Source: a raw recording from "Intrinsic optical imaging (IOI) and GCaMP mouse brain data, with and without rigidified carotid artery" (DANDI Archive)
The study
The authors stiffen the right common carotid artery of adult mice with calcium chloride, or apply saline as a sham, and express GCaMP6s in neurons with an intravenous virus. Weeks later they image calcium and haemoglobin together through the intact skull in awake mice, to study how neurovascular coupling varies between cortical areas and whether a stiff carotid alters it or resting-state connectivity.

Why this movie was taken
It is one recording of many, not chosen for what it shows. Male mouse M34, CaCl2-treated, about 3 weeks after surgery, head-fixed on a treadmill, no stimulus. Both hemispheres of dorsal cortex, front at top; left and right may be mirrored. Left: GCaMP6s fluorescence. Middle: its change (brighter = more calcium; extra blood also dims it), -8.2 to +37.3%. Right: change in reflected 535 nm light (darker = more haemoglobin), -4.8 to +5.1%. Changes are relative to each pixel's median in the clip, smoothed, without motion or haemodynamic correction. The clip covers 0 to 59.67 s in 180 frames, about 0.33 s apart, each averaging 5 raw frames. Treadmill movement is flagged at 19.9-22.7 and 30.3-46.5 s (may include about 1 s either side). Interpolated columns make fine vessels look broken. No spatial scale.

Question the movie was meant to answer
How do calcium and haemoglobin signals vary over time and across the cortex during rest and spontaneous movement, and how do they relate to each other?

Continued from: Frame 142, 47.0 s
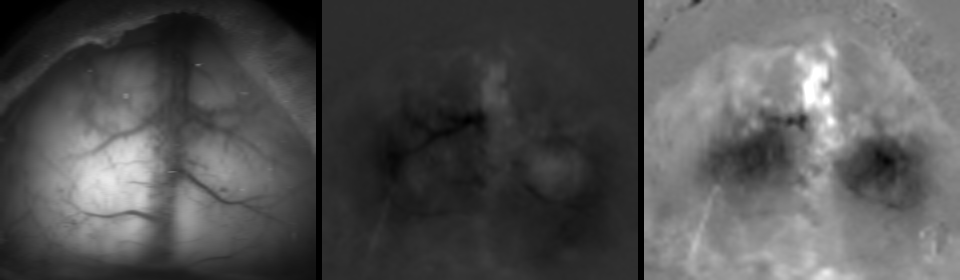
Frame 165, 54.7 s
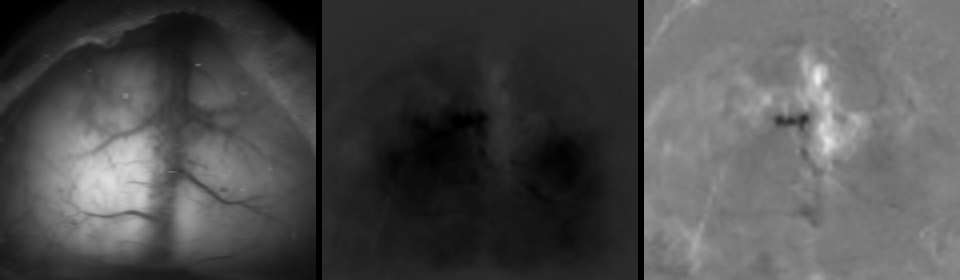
Parietal neurons fall into a prolonged undershoot after running, while the blood they recruited drains away slowly. By 47.7 s the last one-sided focus is gone and medial parietal calcium then falls to 7 to 8% below median on both sides, where it stays almost flat from 49 s. Residual haemoglobin deepens the early dip, but by about 2 points at most. Tissue blood is back to within half a percent of median by 53.3 s while calcium stays low. Reduced spiking in the territory that had been active is therefore likely, perhaps through adaptation, inhibition or lost arousal.

Haemoglobin loses half its excess in about two seconds, slightly later in the hemisphere that stayed active longer, but then drains in a tail lasting beyond five seconds, slower than after the first run. Slow emptying of capillaries and venules after sustained dilation could explain this.

Anterolateral neurons brighten on both sides by 50.7 to 51.0 s without flagged movement and swing below median by 52.0 s, when frontal tissue darkens slightly, a suggestive delayed blood response. The medial vessel segment stays dark, and the midline beside it pale, as parietal tissue clears; slow venous volume change is possible there.

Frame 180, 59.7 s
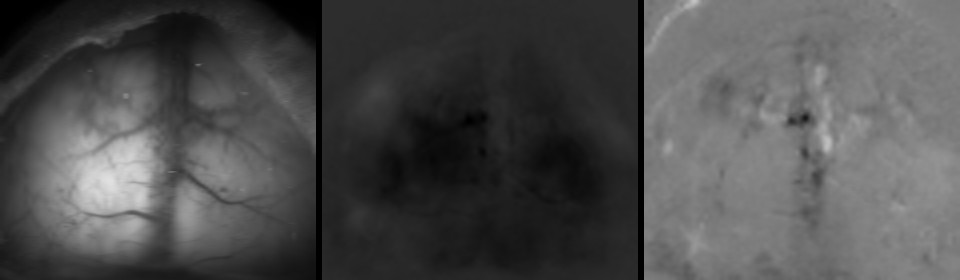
Parietal neurons stay in their post-run undershoot to the end of the clip, more than ten seconds after movement stopped. Medial parietal calcium remains 5 to 8% below median on both sides, fluctuating slightly, with no clear recovery by 59.7 s. Visual and retrosplenial signals have also sunk, but only by 2 to 3% from their levels before running. Bleaching or a slow drift may thus supply part of the deficit, while the larger parietal part probably reflects adaptation, inhibition or low arousal.

Parietal haemoglobin reaches median at about 57 s and rises only slightly beyond it, without regaining the paleness it had before running, so vessels still hold a little more blood than at first. Absorption by this remainder could account for about a point of the undershoot.

Frontolateral tissue in one hemisphere gains a small patch of haemoglobin by 59.7 s. Calcium there rises by several percent from below median in the same second, so a coupled response is unproven.

Along the anterior midline, the bright strip and dark vessel segment shrink together. The brain does not measurably move during this time, so slow recovery of venous volume is likelier than relaxing displacement. The posterior midline darkens modestly; slow venous filling is possible.

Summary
In awake cortex, active neurons and astrocytes signal arterioles to dilate, so blood volume normally follows activity. Here resting neurons produced brief bouts, including a bilateral posterior-parietal one at 5.3-7.0 s, with a small parietal blood rise that peaked about a second after the calcium but began with a cortex-wide step. As the first movement began (19.7-21.7 s), parietal and then posterolateral, probably visual, neurons surged on both sides, probably through limb feedback and arousal. Fine vessels filled from about 21 s, peaked around 23 s as calcium collapsed, and largely cleared by 25.3 s. The second run repeated this sequence from 30.7 s, with widespread hyperaemia by 33.0 s. Visual activity then faded and posterior blood drained, while parietal neurons stayed active and their blood volume, after a partial dip near 35 s, grew to a plateau at 38-46 s. Parietal calcium collapsed at 46-47 s; haemoglobin halved in about two seconds, then drained in a longer tail. Parietal calcium stayed about 5% below its pre-run level to 59.7 s, a small part of that through residual blood absorption and slow drift.

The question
The movie answers this partly. Spontaneous movement clearly dominates both signals: compare rest at 14.7 s with running at 33.3 s. Calcium is strongest and longest in parietal cortex and briefer in visual cortex. Anterolateral signal changes little with running, but dips when posterior cortex begins to rise, even at rest. At run onsets haemoglobin trails calcium by about 0.5 to 1.2 s at half-rise in parietal, visual and retrosplenial cortex alike, so blood remains high as calcium falls at 22.3-23.7 s. No regional difference in lag is clear. Slower, cortex-wide haemoglobin swings, as at 35 and 41-45 s, ride on the local response and can imitate coupling or its loss. Resting pairings are only suggestive. Two runs, uncorrected absorption and motion, and coarse sampling prevent firm coupling estimates; one animal cannot reveal any effect of carotid stiffening.

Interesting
Parietal calcium stays below its pre-run level for more than ten seconds after running, in the territory that had been active (48.3-59.7 s). It lies about 5% below the level before the run, against 1 to 3% in other cortex, and residual blood explains roughly a point. Adaptation, inhibition or low arousal could reduce spiking. A sham mouse from the same dataset also dipped a few percent after a run, so stiffening need not be involved. The dip is clear, its neuronal origin moderately likely. Haemodynamic correction with electrophysiology, across runs of different lengths, would test it.

Hyperaemia during the second run narrows from a wide posterior-parietal territory at 33 s to parietal cortex alone by 36 s, as calcium does. Local coupling could explain this without a separate arousal-driven phase, since the parietal excess over frontal cortex barely dipped. I am moderately confident in the pattern, less in the cause. Pupil tracking, adrenergic blockade and imaging of arteriole diameter could separate local from global parts.

Posterolateral neurons surge at both run onsets but fall to about 5% above median by 38 s and to median only near 45 s, while parietal neurons stay active. Visual cortex may signal a change of state more than running itself. The fading was seen in one long run here, and more weakly in the sham mouse, so confidence is modest. Repeated runs in darkness, with speed recorded and visual areas mapped, would test this.

